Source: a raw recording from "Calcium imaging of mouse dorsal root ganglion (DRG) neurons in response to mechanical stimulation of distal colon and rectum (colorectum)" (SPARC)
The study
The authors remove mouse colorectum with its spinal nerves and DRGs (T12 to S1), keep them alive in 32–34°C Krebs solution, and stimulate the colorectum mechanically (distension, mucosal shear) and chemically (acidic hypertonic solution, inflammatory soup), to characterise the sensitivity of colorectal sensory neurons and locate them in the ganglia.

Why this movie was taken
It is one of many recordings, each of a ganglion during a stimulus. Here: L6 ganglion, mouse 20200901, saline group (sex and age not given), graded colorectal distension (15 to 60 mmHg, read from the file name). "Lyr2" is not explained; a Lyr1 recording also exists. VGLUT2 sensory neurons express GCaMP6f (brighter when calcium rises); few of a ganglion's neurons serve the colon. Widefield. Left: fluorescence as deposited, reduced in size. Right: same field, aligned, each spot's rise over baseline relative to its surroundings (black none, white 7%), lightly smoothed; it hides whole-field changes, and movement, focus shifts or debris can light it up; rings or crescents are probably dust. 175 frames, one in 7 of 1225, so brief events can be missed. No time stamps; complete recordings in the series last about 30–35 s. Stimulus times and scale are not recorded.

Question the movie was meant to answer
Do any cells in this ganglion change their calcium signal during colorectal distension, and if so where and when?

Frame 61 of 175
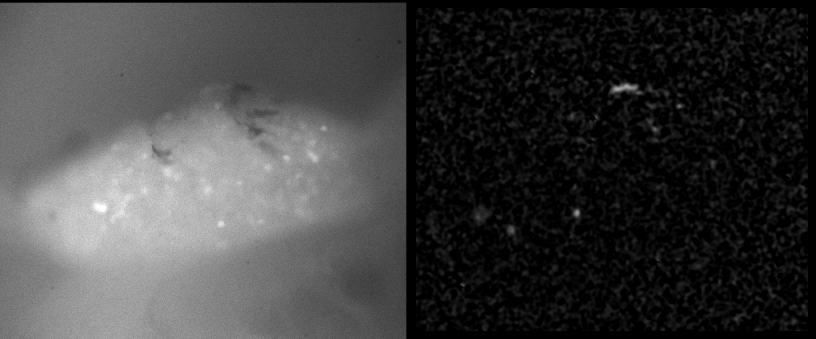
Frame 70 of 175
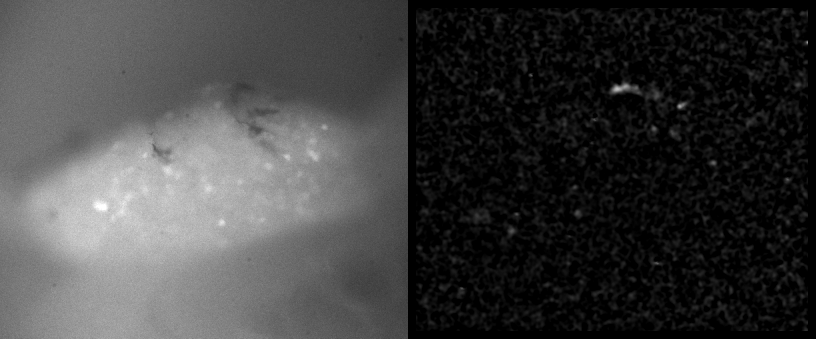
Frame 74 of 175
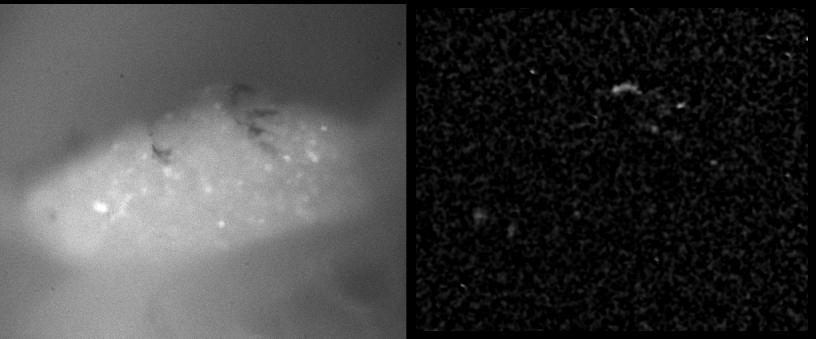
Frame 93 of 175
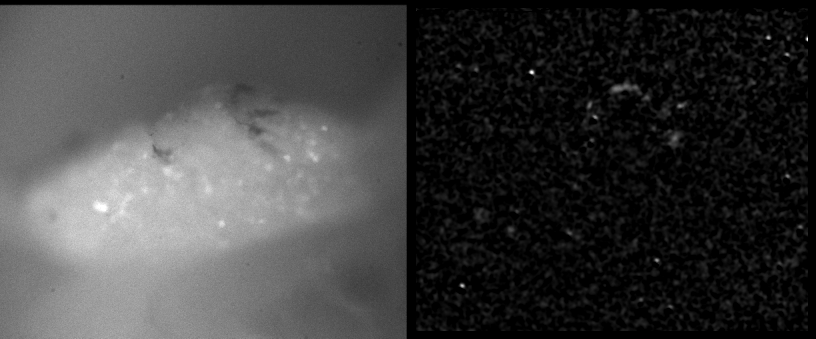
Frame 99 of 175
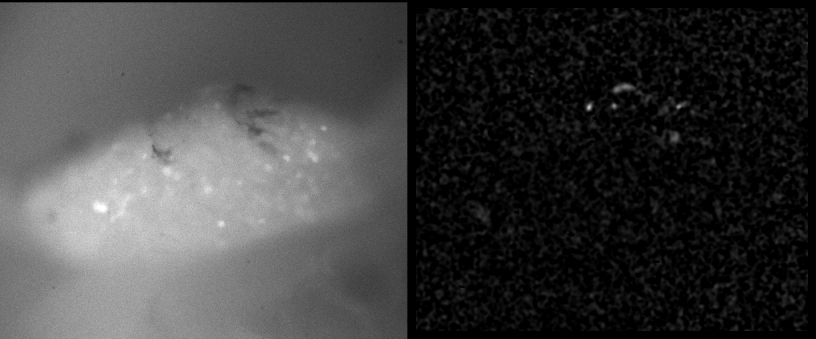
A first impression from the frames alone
The second neuron fires once after each probable pressure release, with a shrinking delay. The notes date this soma's four rises to about frames 49, 77, 101 and 131, and the ends of the four ganglion displacements to about 31, 64, 97 and 129. That gives one bout per release, after roughly 18, 13, 4 and 2 frames. No bout precedes the first release, and none follows the fourth bout before the movie ends. Measured from step onset, the delays are inconsistent (about 9, 4, 28 and 25 frames). A free-running cell firing every 24-30 frames might also have fired around frames 20-25 and 155-160, but did not. Inference: this may be an off-response that comes sooner after larger steps, perhaps through rebound of the gut wall or of the ending. A slow oscillator drifting against the stimulus is the main rival. With four events, chance is possible, and the earlier notes report the cell silent in Lyr1.

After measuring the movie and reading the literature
Bursting neuron not shown to follow pressure release
One sensory neuron really does light up four times while the gut is stretched and released, but four bursts in one recording do not show that it follows each release, because intermittent bursting drifting past the regular stimulus gives the same picture about one time in six.

The tests that would decide this could not be run: there is no pressure record, no varied hold length, no unstimulated recording of this cell, and only one frame in seven.

What is seen: one neuron, one movie, four rises. A compact soma mid-ganglion brightens by 4 to 7% over a baseline scatter below 0.5%, with a fixed footprint and a steady surround. It is present in the left fluorescence panel, so the smoothed right panel did not make it. Taking one frame in seven blurs start times and can hide single spikes, but could not create four rises lasting some 15-30 frames each.

The stimulus was rebuilt from ganglion displacement: about 7-31, 40-64, 73-97 and 106-129, with similar border times in the L5 and T13 movies. The source paper gives 5-s steps at 15 to 60 mmHg; matching steps to pressures is inference.

The reader's count holds: one start in each of four release intervals. The rest weakens. Only 2 of 4 starts come within 7 frames of a release. The delay shrinks steadily at 1 of 4 ways of defining a start (18, 13, 4, 3 at 10% of the rise; 21, 14, 6, 12 at half rise), because the last bout is a slow ramp. Phases relative to release are not concentrated. Starts about 27 frames apart slip earlier against a 33-frame cycle, and such trains give the whole pattern in 14-20% of simulated or shifted cases.

Against my own reading: the clock is loose. It fits the first signs of each rise to 2 frames, but at half to three-quarter rise its error (5-6 frames) nearly equals the scatter of the release delays. I therefore claim intermittent firing not shown to be locked, rather than a true oscillator. Two other somata, one here and one in the shear movie without displacement steps, also fire intermittently.

In the other movies, 0 of 164 spots repeat the pattern. Some release-locked spots do exist, contrary to my first draft: six of 45 in zymosan L6 and one each in L5 and T13. Of seven zymosan spots examined, six look like edge or surround artefacts and one is unresolved. The same measure finds onset locking in 10 of 45 spots of that movie, so it can detect locking.

The nearest opened paper, PMC7991386, uses the same preparation and, in the passages read, describes no release response. Ongoing colonic and rectal afferent firing is known. Intermittent, unlocked firing is most likely, about 65%; a true off-response about 5-7%. The cause of the spacing is untested.

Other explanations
1. Off-response with shrinking delay (the finding): about 7%. For: 4 of 4 intervals hold one start. Against: only 2 of 4 starts within 7 frames of release, starts 1 and 2 lie inside the next step, shrinkage holds at 1 of 4 start definitions, 0 of 5 other movies repeat it.
2. Delayed on-response to steps 2 and 3 (probably 30 and 45 mmHg) plus irregular later activity: about 15%. For: starts 9 and 3-4 frames into those steps. Against: bout 3 starts about 5 frames before step 4 and fades during it; bout 4 follows it.
3. Contraction-driven colonic afferent, or a non-colonic neuron: both fall inside the best explanation and cannot be separated; no gut-motion record.
4. Motion, focus, dust: under 3% for the soma itself (fixed footprint, steady ring, seen in the left panel). It does explain look-alikes: (180,107) in the main movie is a star-shaped fleck brightening before release 3, and six of the seven release-locked spots examined in zymosan L6 are crescents, edges or diffuse patches, with changes near 1% as the surrounding ring falls.

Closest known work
Nearest: PMC7991386 (opened). Same: ex vivo colorectum-DRG preparation, VGLUT2-GCaMP6f, stepped distension. Differs: classes cells by responses to pressure, no release timing. PMC6513768 (opened by keyword): same group, L5-S1 colorectal afferents; no off-response in the passages returned. PMC3791392 (opened by keyword): ongoing discharge in mouse colon afferent endings under maintained stretch, muscle paralysed; shows ongoing firing is known, but at endings and without release. PMC5298880 (opened by keyword): irregular spontaneous firing in 24 of 28 human rectal nerve trunks, with quiet spells up to 30 s; multiunit. Searches for off or release responses returned no matching title. Left as new: nothing established; intermittent firing is a known kind, and release locking is not shown.

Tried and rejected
Motion for the soma: rejected. Pure onset locking: rejected (delays 9, 3, 28, 26). (180,107) as a second release cell: rejected as a fleck. Synchrony with (305,162): correlation 0.13. Lyr1 as negative control: weak, since the soma is invisible at rest.
My first draft said no release-locked cell was seen in the five other movies. The automated check contradicted that: spots with starts within 7 frames of at least 3 of 4 releases were main 1 of 27, Lyr1 0 of 26, L5 1 of 41, T13 1 of 41, zymosan L6 6 of 45, shear 0 of 11 (no steps). Main's is (305,162), with nine starts and also near 2 onsets; T13's is (120,158), with ten starts; many starts hit by chance. L5's was not identified individually. In zymosan L6 I examined seven release-scored spots: six are artefact-like; (290,42) is a compact spot in the right panel whose left-panel change after the four releases is -0.2, 0.4, 1.0 and 2.8%, unresolved. One zymosan spot also had one start per release, not shrinking, and was not traced. Positive control: 10 of 45 zymosan spots follow at least 3 of 4 step onsets, so the measure does find locking.
A first panel split of the stacked movies was wrong and redone.

